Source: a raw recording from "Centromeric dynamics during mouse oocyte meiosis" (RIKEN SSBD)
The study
Confocal time-lapses of mouse oocytes in meiosis, covering SUMO, PIAS ligases, Sgo2 and PP2A at centromeres, and centromeric cohesion. The listed sets include SUMO2 and SUMO3 in conjugatable (gg) form, SUMO3 in non-conjugatable (ga) form, and UBC9, the SUMO-conjugating enzyme.

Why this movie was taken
It is one of several oocyte recordings, apparently made to compare where these tagged proteins are during meiosis. It was not chosen for what it shows and may be uneventful. By folder name, the oocyte expresses tagged SUMO3gg (green). Magenta is not named; it is probably H2B-mCherry (chromosomes). Single view, maximum projection of 10 planes 2.7 µm apart, so depth is lost; 0.085 µm per pixel, 30 µm field. 112 frames about 6.62 min apart, 0 to 734.4 min from the start of this recording; meiotic stage at the start is not recorded. It is one of two recordings in the session, probably consecutive parts. No treatment is stated. Whole-field jumps are probably re-centring. Smoothed, gamma 0.8, fixed contrast per channel, bleaching uncorrected; 4 frames are black (missing).
Question the movie was meant to answer (inferred): where is tagged conjugatable SUMO3 relative to the chromosomes, and does its distribution change over the recording?

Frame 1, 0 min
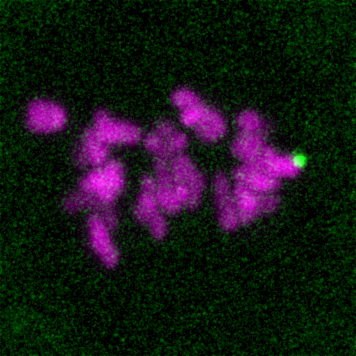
A mouse oocyte is being followed through meiosis, where 20 bivalents (paired homologues held together by chiasmata and arm cohesin) attach to a spindle that forms without centrosomes. At anaphase I the homologues separate, while Sgo2 and PP2A protect centromeric cohesin so that sister chromatids stay joined until meiosis II. SUMO3 is a small protein modifier. In its diglycine form it can be joined to target lysines by UBC9, often helped by PIAS ligases, and removed again by SENP proteases. The experiment asks where this conjugatable pool sits relative to the chromosomes.

The chromosomes, probably marked by H2B-mCherry, are already condensed into short, thick, separate bodies with no nuclear outline around them. They are spread out rather than lined up in a plate, and one lies apart from the rest, which best fits prometaphase I. A sister oocyte's earlier recording runs through nuclear envelope breakdown and ends in the arrangement with which its next one starts, so this oocyte is probably 1 to 2 h past breakdown.

SUMO3 is faint, with a weak haze over the chromosomes about 1.6 times the signal just around them. A non-conjugatable SUMO3 sister has a similar but weaker haze soon after breakdown, so it need not be conjugated and may be left from the nuclear pool. One intense focus sits at the tip of one chromosome. Mouse centromeres lie near chromosome ends, but a single focus among so many chromosomes is not a general centromere pattern. A sister oocyte carries a similar lone focus after breakdown, so it is probably a remnant of a SUMO-rich nuclear body, and the projection cannot prove contact.

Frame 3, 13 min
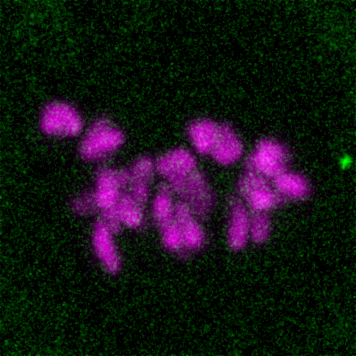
The SUMO3 focus separates from the chromosomes, so it is not a fixed part of a centromere, and its earlier contact with a chromosome tip was transient or only an overlap in projection. By 7 min it lies about 2 µm beyond the nearest chromosome, and by 13 min between 3 and 4 µm away, while that chromosome stays with its group. This favours a free SUMO-rich body or aggregate drifting or being carried through the cytoplasm, perhaps outward along spindle microtubules, which are not labelled here. It also looks smaller and dimmer at 13 min, which could mean disassembly or movement out of the imaged depth.

The bivalents shift and turn relative to their neighbours, and a second one now stands clear beside the outlying one. They form no plate and no two separating sets, consistent with prometaphase I, when kinetochores are probably still making and correcting attachments. The weak SUMO3 haze over the bivalents persists, about 1.6 times its surroundings, but no foci mark their ends.

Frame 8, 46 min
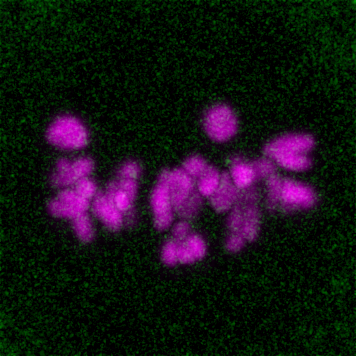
The bivalents keep reorienting without congressing, as expected in prometaphase I if kinetochores are still gaining and correcting attachments. The set still spans about 23 µm by 14 µm at 46 min, almost as at 13 min, but individual bivalents change places. The outlying pair closes up and overlaps by 33 to 40 min, then one stands alone again while its former partner appears to rejoin the group. Another becomes a lone round body at the opposite flank, perhaps turned end-on, and a two-lobed one moves clear of the central group. These local, unsynchronised movements fit spindle forces on single bivalents, although the spindle is unlabelled. No two sets separate, so there is no sign of anaphase I.

The SUMO3 focus becomes a faint streak at 20 min and is absent from 26 min. It lay near the field's edge, so it may have dispersed or simply left view. The haze over the bivalents is fading: its excess over the surroundings falls by more than a third between 0 and 46 min, while the chromosome label stays equally bright. SUMO3 left from the nucleus may be dispersing or being removed. No centromeric foci appear.

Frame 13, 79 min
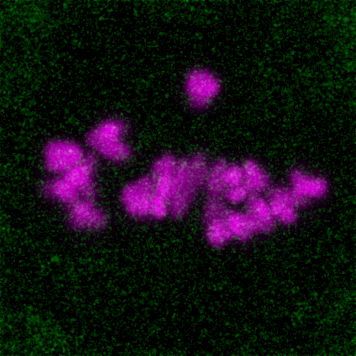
The bivalents start to gather into a narrower band, but congression remains incomplete. The two-lobed bivalent that had moved clear of the central group returns to it by 66 min, and apart from one outlier the set narrows from about 13 to 11 µm across while still spanning about 24 µm lengthwise. In other mouse oocytes, prometaphase bivalents form a belt around the young spindle. This band may be a loose one seen side-on, but the spindle is unlabelled.

The lone round bivalent goes the other way, its gap from the group widening from roughly 1 to nearly 4 µm, mostly by 66 min. One pole may be pulling it without a stable opposing attachment. Near one end of the band, a bivalent bends into a V from 60 to 73 min and leaves its neighbour, which then probably joins the central group. The resulting clusters are unequal and irregular, so this is not anaphase I.

SUMO3 stays diffuse, without persistent chromosomal or centromeric foci.

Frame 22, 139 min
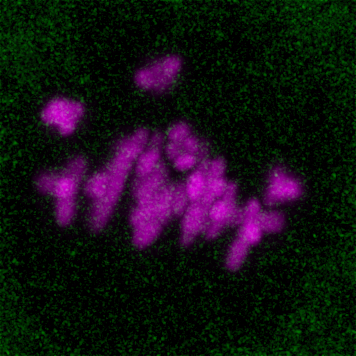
Many bivalents now turn onto a common axis and lengthen, which best fits biorientation: homologous kinetochores pulled toward opposite poles while chiasmata and arm cohesin hold the pair together. Parallel rods appear at one end of the band and in its middle by 106 to 119 min and are clearest at 132 min. They lie roughly across the band, so the unlabelled spindle axis probably runs along them. By 139 min one bivalent appears as an open ring, as expected when chiasmata near both ends join the homologues.

Congression is not finished. The long-standing outlier comes close to the band by 106 to 119 min, then moves off again and looks two-lobed at 139 min, suggesting unstable attachment. A second bivalent on that side and one near the opposite end of the band also stand apart. No two sets separate, so this remains prometaphase I.

SUMO3 remains diffuse and weaker around the chromosomes, without clear foci at the ends of the stretched bivalents, where kinetochores would be expected.

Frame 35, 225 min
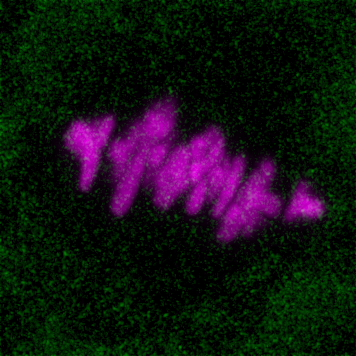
The bivalents now align into something close to a metaphase I plate, which implies that most have become bioriented. The long-standing outlier and a neighbour reach the row by 152 min. One of the two stands just clear again at 159 min, stretched toward the pole, and neither is distinct by 165 min, so their homologues have probably gained opposing attachments. The rods then turn more nearly parallel, and from 185 min the set is a side-on band 22 to 23 µm long. The rods cross it, supporting a spindle axis along their length.

The ends of the band lag. At one, a bivalent overlaps its neighbour at 165 min, sits poleward of it from 179 to 212 min, then overlaps it again from 218 min, which fits unstable attachment or unequal pull. At the other, a triangular bivalent has joined the row but remains separated by a small gap. Homologues stay together, with no anaphase I.

The weak SUMO3 haze over the chromosomes has faded to nearly the level of its surroundings. The whole area around them stays low, perhaps partly because the spindle region holds less SUMO3. Alignment brings no detectable centromeric foci.

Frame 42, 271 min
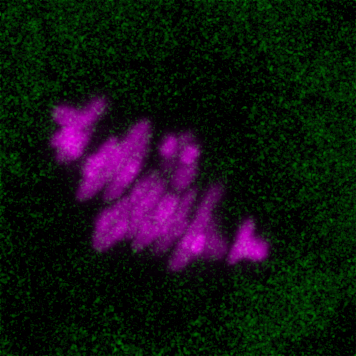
The bivalents do not hold their near-metaphase alignment, so the plate at 225 min was provisional and several attachments are probably still being corrected. One bivalent near an end of the band extends far toward one pole at 238 min, perhaps overlapping another, but the projection is back within the row by 251 min. Mid-band bivalents then bulge toward the opposite pole, and by 271 min a hook-shaped one with two bright tips stands almost clear there. Its neighbours sit toward the other pole, making the row staggered and wider, about 12 µm instead of 11.

Most rods still cross the band. Band and rods tilt the same way, probably because the unlabelled spindle turns. At the ends, the branched bivalent becomes more compact and the triangular one stays a little apart. These single-bivalent displacements, without two separating sets, argue against anaphase I. SUMO3 remains diffuse, low around the chromosomes and without centromeric foci, even on displaced bivalents.

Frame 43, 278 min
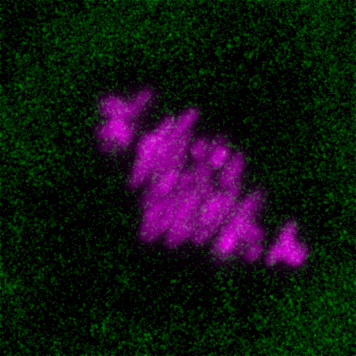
The mid-band bivalents pull back together over these 7 minutes, which suggests their displacement was a correctable imbalance of forces rather than a lost attachment. The two bright tips that stood clear on one poleward side move about 1 µm back toward the row, and the gap behind them fills. A neighbouring bivalent now bridges the dark space that separated the middle of the band from the pair of rods beside it, and the row narrows slightly. One probable explanation is that the pull from the opposite pole strengthened, or that a faulty kinetochore attachment was replaced.

A rod beside the bright tips now looks separate, so the "hook" at 271 min may have been two overlapping bivalents rather than one.

The row tilts a few degrees further, consistent with continued spindle turning, while the branched and triangular bivalents keep their end positions. No two sets separate, so anaphase I has not begun. SUMO3 stays diffuse and low around the chromosomes, without centromeric foci.

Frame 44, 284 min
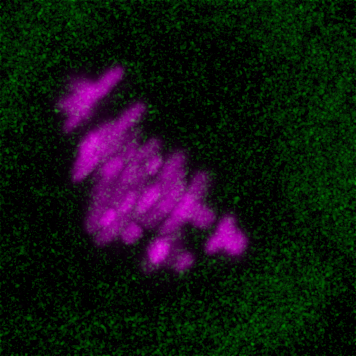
The bivalents are under strong opposing pulls, but most homologues still hold together. The two bright tips that stood out mid-band have drawn back about another 1 µm into the row, supporting the earlier reading of a correctable force imbalance. The branched end bivalent extends an arm about 2 to 3 µm toward the same pole while its other end barely moves. It now lies parallel to its neighbours, as expected if it is gaining biorientation.

Near the triangular bivalent, two lobes shift 1 to 2 µm toward the opposite pole, and a dark gap opens behind them while the chromosomes on the far side move slightly the other way. This could be the first homologue separation, but a whole bivalent pulled poleward, or tips joined by thin, stretched chromatin, would look similar. The row has not widened throughout, so this is not yet clear anaphase I.

SUMO3 remains diffuse and low around the chromosomes, without foci on the stretched tips.

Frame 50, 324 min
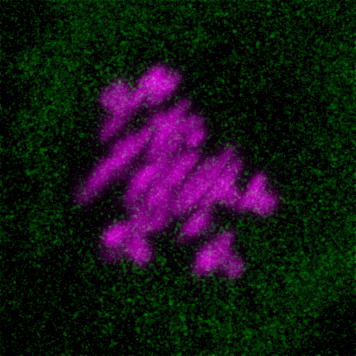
The oocyte is losing alignment rather than entering anaphase I, since chromosomes leave the row one at a time and most bivalents still stretch across it. The two lobes near the triangular bivalent become one compact, two-lobed body that stands clear by 298 min, then hovers near the row. By 304 min a second two-lobed body stands clear on the same poleward side, in the mid-band region, and its base touches the row again by 324 min. The bivalents that drew back at 278 to 284 min lay on the other poleward side and do not come out again, so that correction held while different ones were lost.

Without matching bodies moving to the opposite pole, whole bivalents with unstable attachments are the simpler reading. Their compact, splayed shape could also fit single homologues that separated early, which the projection cannot exclude.

At the other end, the branched bivalent resolves into two joined lumps by 324 min, perhaps stretched homologues or overlapping bivalents. Long parallel rods imply that tension across most bivalents persists. SUMO3 remains diffuse and low around the chromosomes, without foci on the displaced ones.

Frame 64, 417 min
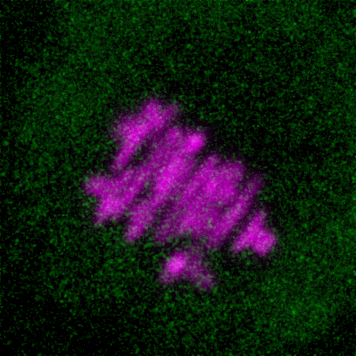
The bivalents largely recover their alignment, so the loss of order at 324 min was local and reversible, and one of them still fails to congress. The row also gathers inward, from about 19.5 to 17 µm long, so the belt of bivalents is drawing into a smaller plate. The two-lobed body in the mid-band region draws back by 337 min and is absorbed into the row by 357 min, as expected of a whole bivalent regaining opposing attachments rather than a homologue that had separated early. Others nearby protrude toward the same pole at 371 to 384 min, then pull back. By 417 min long parallel rods fill the row, so cohesion and chiasmata still hold most homologues together under tension.

The two-lobed outlier stays on its poleward side. It touches rod tips on and off from 357 to 390 min, stands clear at 404 min and remains just off the row at 417 min, which fits pull mainly from one pole. An unstable attachment there could help sustain the spindle checkpoint, although a few misaligned bivalents are thought not to block anaphase in oocytes [PMC3898714]. Anaphase I has not begun.

SUMO3 is no higher on the chromosomes than around them, and without centromeric foci.

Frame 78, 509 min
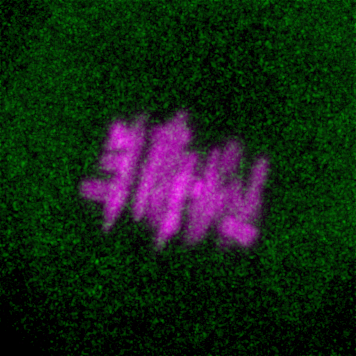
The last persistent outlier finally joins the row, so the bivalents come closer to a complete metaphase I plate than at any earlier time, now about 16 µm long. The two-lobed body does not return smoothly: it touches the row at 423 to 430 min, stands clear again at 437 to 443 min, is in contact by 463 min and protrudes again at 476 min. By 496 min only a slender tip extends poleward along the rod axis, and by 509 min no separate body remains. Its change from splayed lobes to an axial tip fits a whole bivalent gaining opposing attachments and coming under tension.

The triangular bivalent loses its gap from the row by 463 min, but remains a compact lump toward one pole, and a short arm juts sideways from the branched end. Attachment may therefore still be imperfect at both ends. Row and rods turn together by about 20°, probably with the unlabelled spindle, and homologues have not separated.

SUMO3 begins to rise on the chromosomes. They go from slightly below their surroundings until about 470 min to about 1.25 times them at 509 min, while the chromosome label barely brightens, so the gain exceeds the general cytoplasmic rise. It is a haze rather than foci.

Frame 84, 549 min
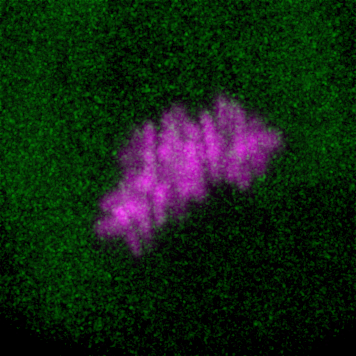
The whole metaphase plate swings round by about 50°, steadily from 509 min and fastest after 523 min, so the unlabelled spindle is probably turning as a unit, carrying its bivalents with it. The rods turn the same way but only by about 10°, and now cross the row obliquely. They also look shorter and overlap more, which may mean that the spindle has tilted in depth, so this is not evidence of lost tension. Oocyte spindles are moved by cytoplasmic actin forces in other work, though rolling of the whole cell would look similar.

The plate also tightens, to about 15 µm long at 523 min. The outlier captured at 509 min stays in the row. At 516 min a two-lobed body protrudes toward the opposite pole instead, probably a different bivalent, and it merges back by 529 min. The triangular lump joins the row by 523 min, and the branched end's side arm and adjoining gap are lost by 543 min. No homologue sets separate.

SUMO3 now outlines the plate, at about 1.4 times its surroundings from 529 to 549 min. Conjugatable SUMO3 is therefore gathering on metaphase chromosomes before anaphase, as a haze without clear centromeric foci. Its low zones flank the turned plate, supporting partial exclusion from the spindle region.

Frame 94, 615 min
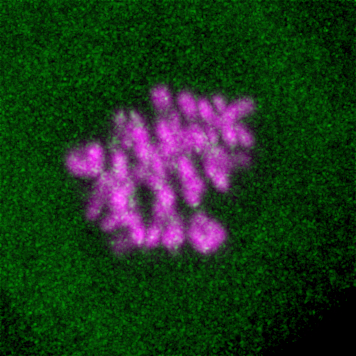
The compact plate opens out into a broad array, most simply because the spindle is turning in depth and the plate is now seen obliquely. The array deepens across the row from about 9 to 14 µm while its long dimension stays near 17 µm, and single bivalents become easier to resolve. Long rods reappear by 595 to 602 min, supporting the earlier view that they only looked shortened at 549 min. Some real loss of alignment, or homologues just beginning to part, cannot be excluded in projection.

Two bivalents do look poorly aligned. One end of the row splits by 562 min and bends poleward by 569 min, and a rounded body stands at that pole-facing side from 589 min. A two-lobed body also moves off the row's flank by 602 min. Both look like whole bivalents, suggesting unstable attachment. By 615 min shorter pieces lie along both poleward edges, but others fill the middle, and no two clean sets have formed.

SUMO3 on the chromosomes stays about 1.3 times its surroundings and becomes punctate. Bright spots appear on them from 576 min and by 615 min are many times denser than in the cytoplasm. Some sit at rod tips, where centromeres would be expected, and others along the rods. The low zones around the chromosomes fade.

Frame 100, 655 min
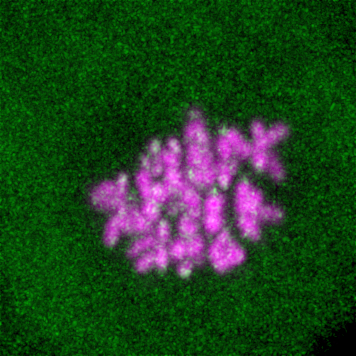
The bivalents stay spread under spindle forces but do not enter anaphase I. Over 40 minutes the set remains about 14 to 15 µm deep across the row, whereas homologues in other mouse oocytes move clearly apart within minutes of anaphase onset. The short pieces along the poleward edges at 615 min are therefore more likely offset or overlapping bivalents, perhaps still in a plate seen obliquely, than early separated homologues.

Attachments still look uneven. The rounded body touches a rod by 629 min, stands clear again by 635 to 642 min and becomes triangular by 655 min. Near it, a thick bivalent with a side arm parts from the branched one from 642 min, leaving a gap. The array tilts one way until about 635 min and then swings back, probably as the unlabelled spindle turns.

SUMO3 keeps building on the chromosomes before homologues part, reaching about 1.4 times its surroundings as the cytoplasm brightens too. Its spots also multiply, to more than 20 times the cytoplasmic density at 655 min, well above noise. Several sit at rod tips, where pole-facing centromeres would be expected, and others form dots and short streaks along the rods. The spots as a whole are not concentrated at the array's outer edge, so both centromeres and chromosome arms may carry SUMO3.

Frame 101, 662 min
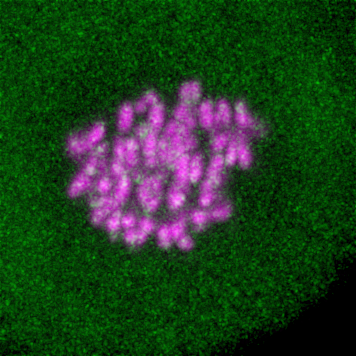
Homologues are probably starting to part, the best candidate so far for anaphase I onset. Within 7 minutes most of the thick, overlapping bodies, including the triangular one, are replaced by many smaller ones. Short rods stand along one poleward edge and small, often paired lobes along the other, with gaps behind several of them. That fits separase cutting arm cohesin and releasing chiasmata, while protected centromeric cohesin would keep sisters paired.

Separation is at most beginning. The array still spans about 14 to 15 µm along the rods, and long rods and overlapping bodies fill its middle, possibly homologues still joined. A spindle turning in depth could also resolve bivalents better, so widening into two sets is needed to confirm it. The cell edge shifts with the chromosomes, so their common displacement is not spindle migration.

SUMO3 stays concentrated on the chromosomes, nearly 1.5 times its surroundings, with spots slightly fewer and dimmer than at 655 min. Possible onset of separation brings no sudden change in its location.

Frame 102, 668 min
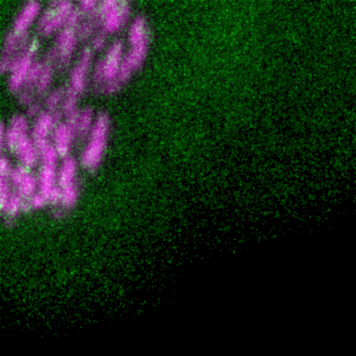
The homologues are separating, so anaphase I is now well supported and the possible onset at 662 min was probably real. The chromosomes form two broad sets with a transverse gap of roughly 1.5 µm where it is clearest. The array grows along the rods from about 14 to 15 µm to at least 18 µm, although part of it lies outside the view. Such rapid parting fits separase having cut arm cohesin, letting the spindle pull homologues apart.

Separation looks incomplete. Dim chromatin and a long rod still span the gap, probably trailing arms or lagging homologues, and each set is deep, with rods overlapping end to end. The cell edge shifts along with the chromosomes, so spindle migration cannot be inferred.

SUMO3 stays on both sets, about 1.4 times its surroundings. Dots lie near rod ends and between rods, too irregular for a general centromere pattern, and there is no band between the sets.

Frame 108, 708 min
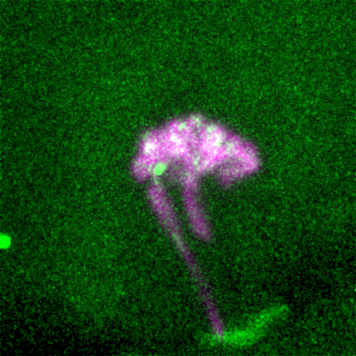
The oocyte completes homologue separation and moves into what looks like cytokinesis and telophase I, confirming anaphase I. By 675 min the two sets are clearly apart, and by 681 min a cleft forms between them. The set that lay nearer the cell edge enters a rounded compartment, probably the first polar body. The other set trails long arms toward the cleft until 688 min, then compacts by 701 min into a cap about 11 µm wide.

Two arms fail to retract. One is stretched into a thread of about 14 µm reaching the cleft, probably a chromosome still tethered by unresolved cohesin or DNA entanglement, which risks missegregation.

SUMO3 now redistributes. It marks the pole-facing tips at 675 min more strongly than the trailing arms, as expected of centromeres leading the way, and rises from about 1.5 times to about twice its surroundings on the compacted chromatin by 701 to 708 min. Bright SUMO3 foci, the largest about 1 µm, also appear in the cytoplasm beside the sets at 675 min, so SUMO-rich bodies may be reassembling. A faint SUMO3 stripe at the cleft at 688 min is a bright band by 701 min, probably at the spindle midzone or midbody. A larger focus by the thread's base may be another such body.

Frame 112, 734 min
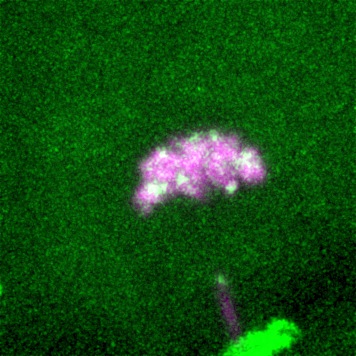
The tether gives way at telophase I: by 715 min a gap separates the oocyte's chromosomes from the thread, and by 721 min the two trailing arms have drawn into the set. The remaining chromatin shortens toward the cleft, from about 11 µm at 721 min to 6 to 7 µm at 734 min, with a SUMO3 dot on its free end. Late resolution of cohesin or DNA entanglement could have released it, but breakage would look similar, so a chromosome fragment may be lost to the polar body or trapped at the cleft.

The oocyte's chromosomes stay condensed in a crescent about 11 to 12 µm wide, with no metaphase II plate yet. SUMO3 persists on them at about twice its surroundings, gathering by 728 to 734 min into fewer, uneven patches that fit clustered centromeres only partly, as several face the cleft.

The SUMO3 band thickens and brightens strongly, supporting accumulation at the probable midbody. The larger focus at the thread's base is no longer distinct by 715 min.

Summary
In meiosis I, the spindle must pull the homologues of each bivalent toward opposite poles, while arm cohesin and chiasmata hold them together until separase acts. This oocyte started with scattered bivalents in prometaphase I, probably 1 to 2 h after nuclear envelope breakdown. They gathered into a band, many stretched along a common axis by 106 to 139 min, and they approached a plate at 225 min. Bivalents left the row at 271 to 324 min and the last persistent outlier was captured by 509 min. The row meanwhile shortened from about 23 µm at 225 min to about 15 µm at 523 min, so congression progressed despite single losses. The plate swung by about 50° at 509 to 549 min. It looked broader from about 576 min, probably in large part because it was seen obliquely.

Anaphase I probably began near 662 min. It was well supported at 668 min and clear by 675 min. A cleft followed at 681 min, and one chromosome set entered the probable polar body. A chromatin thread reached from the oocyte's set to the cleft, then lost its link to that set by 715 min. The oocyte's chromosomes were still condensed at 734 min, with no metaphase II plate.

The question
The movie answers in large part: chromosomal SUMO3 falls, then rises before anaphase. A weak haze over the chromosomes, about 1.6 times the signal around them at 0 min, faded to nearly nothing by about 200 min; the focus at 0 min soon left its chromosome. SUMO3 was no higher on chromosomes than around them from about 258 to 470 min. It then rose to about 1.25 times its surroundings at 509 min and 1.4 times at 549 min. Spots multiplied on the chromosomes from 576 to 655 min, some at rod tips and others along the rods. SUMO3 marked pole-facing tips at 675 min, doubled over its surroundings by about 708 min, and formed uneven patches at 734 min, with an intense band at the probable midbody. Sister oocytes with conjugatable SUMO3 or SUMO2 also gain chromosomal signal before anaphase, then a band at the division site and bright patches on the chromosomes.

Centromeric location remains unproven without a centromere marker. Cytoplasmic SUMO3 also rose severalfold from about 200 to 655 min, so part of the change may follow reporter level, and tagged SUMO3 need not be conjugated. A non-conjugatable sister also shows a faint early haze, and its available recording ends in early prometaphase. Antibody staining elsewhere placed SUMO-2/3 on mouse oocyte chromosomes at metaphase I, but not at the anaphase I midzone [PMC11496499].

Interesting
1. SUMO3 returns to the chromosomes about three hours before homologues separate, then rises again on compacted chromatin and at the cleft. Rising reporter, or altered SENP or ligase activity, could drive the first step and falling CDK1 activity the second. The change is clear, its cause a guess. Measure chromatin-to-cytoplasm ratios in SUMO3gg and SUMO3ga oocytes through anaphase, block conjugation, and label centromeres and midzone microtubules.

2. The detached thread has a SUMO3 dot on its free, oocyte-facing end. Mouse centromeres lie near chromosome ends, so this could be a centromere-bearing lagging chromosome rather than an acentric fragment. The thread is clear, the dot's identity uncertain. Label centromeres and count chromosomes in the egg and polar body; test whether topoisomerase II inhibition or altered separase activity changes thread frequency.

3. Bivalents congress and fall out for hours before anaphase. Many bivalents need one or more rounds of error correction in oocytes [PMC3898714], and the sister oocytes also keep stray bivalents for hours, so this may be ordinary; SUMO expression or imaging could still prolong it. The instability is well supported, the cause unknown. Compare uninjected oocytes, label kinetochores, microtubules and Mad2, and test cold-stable attachments.

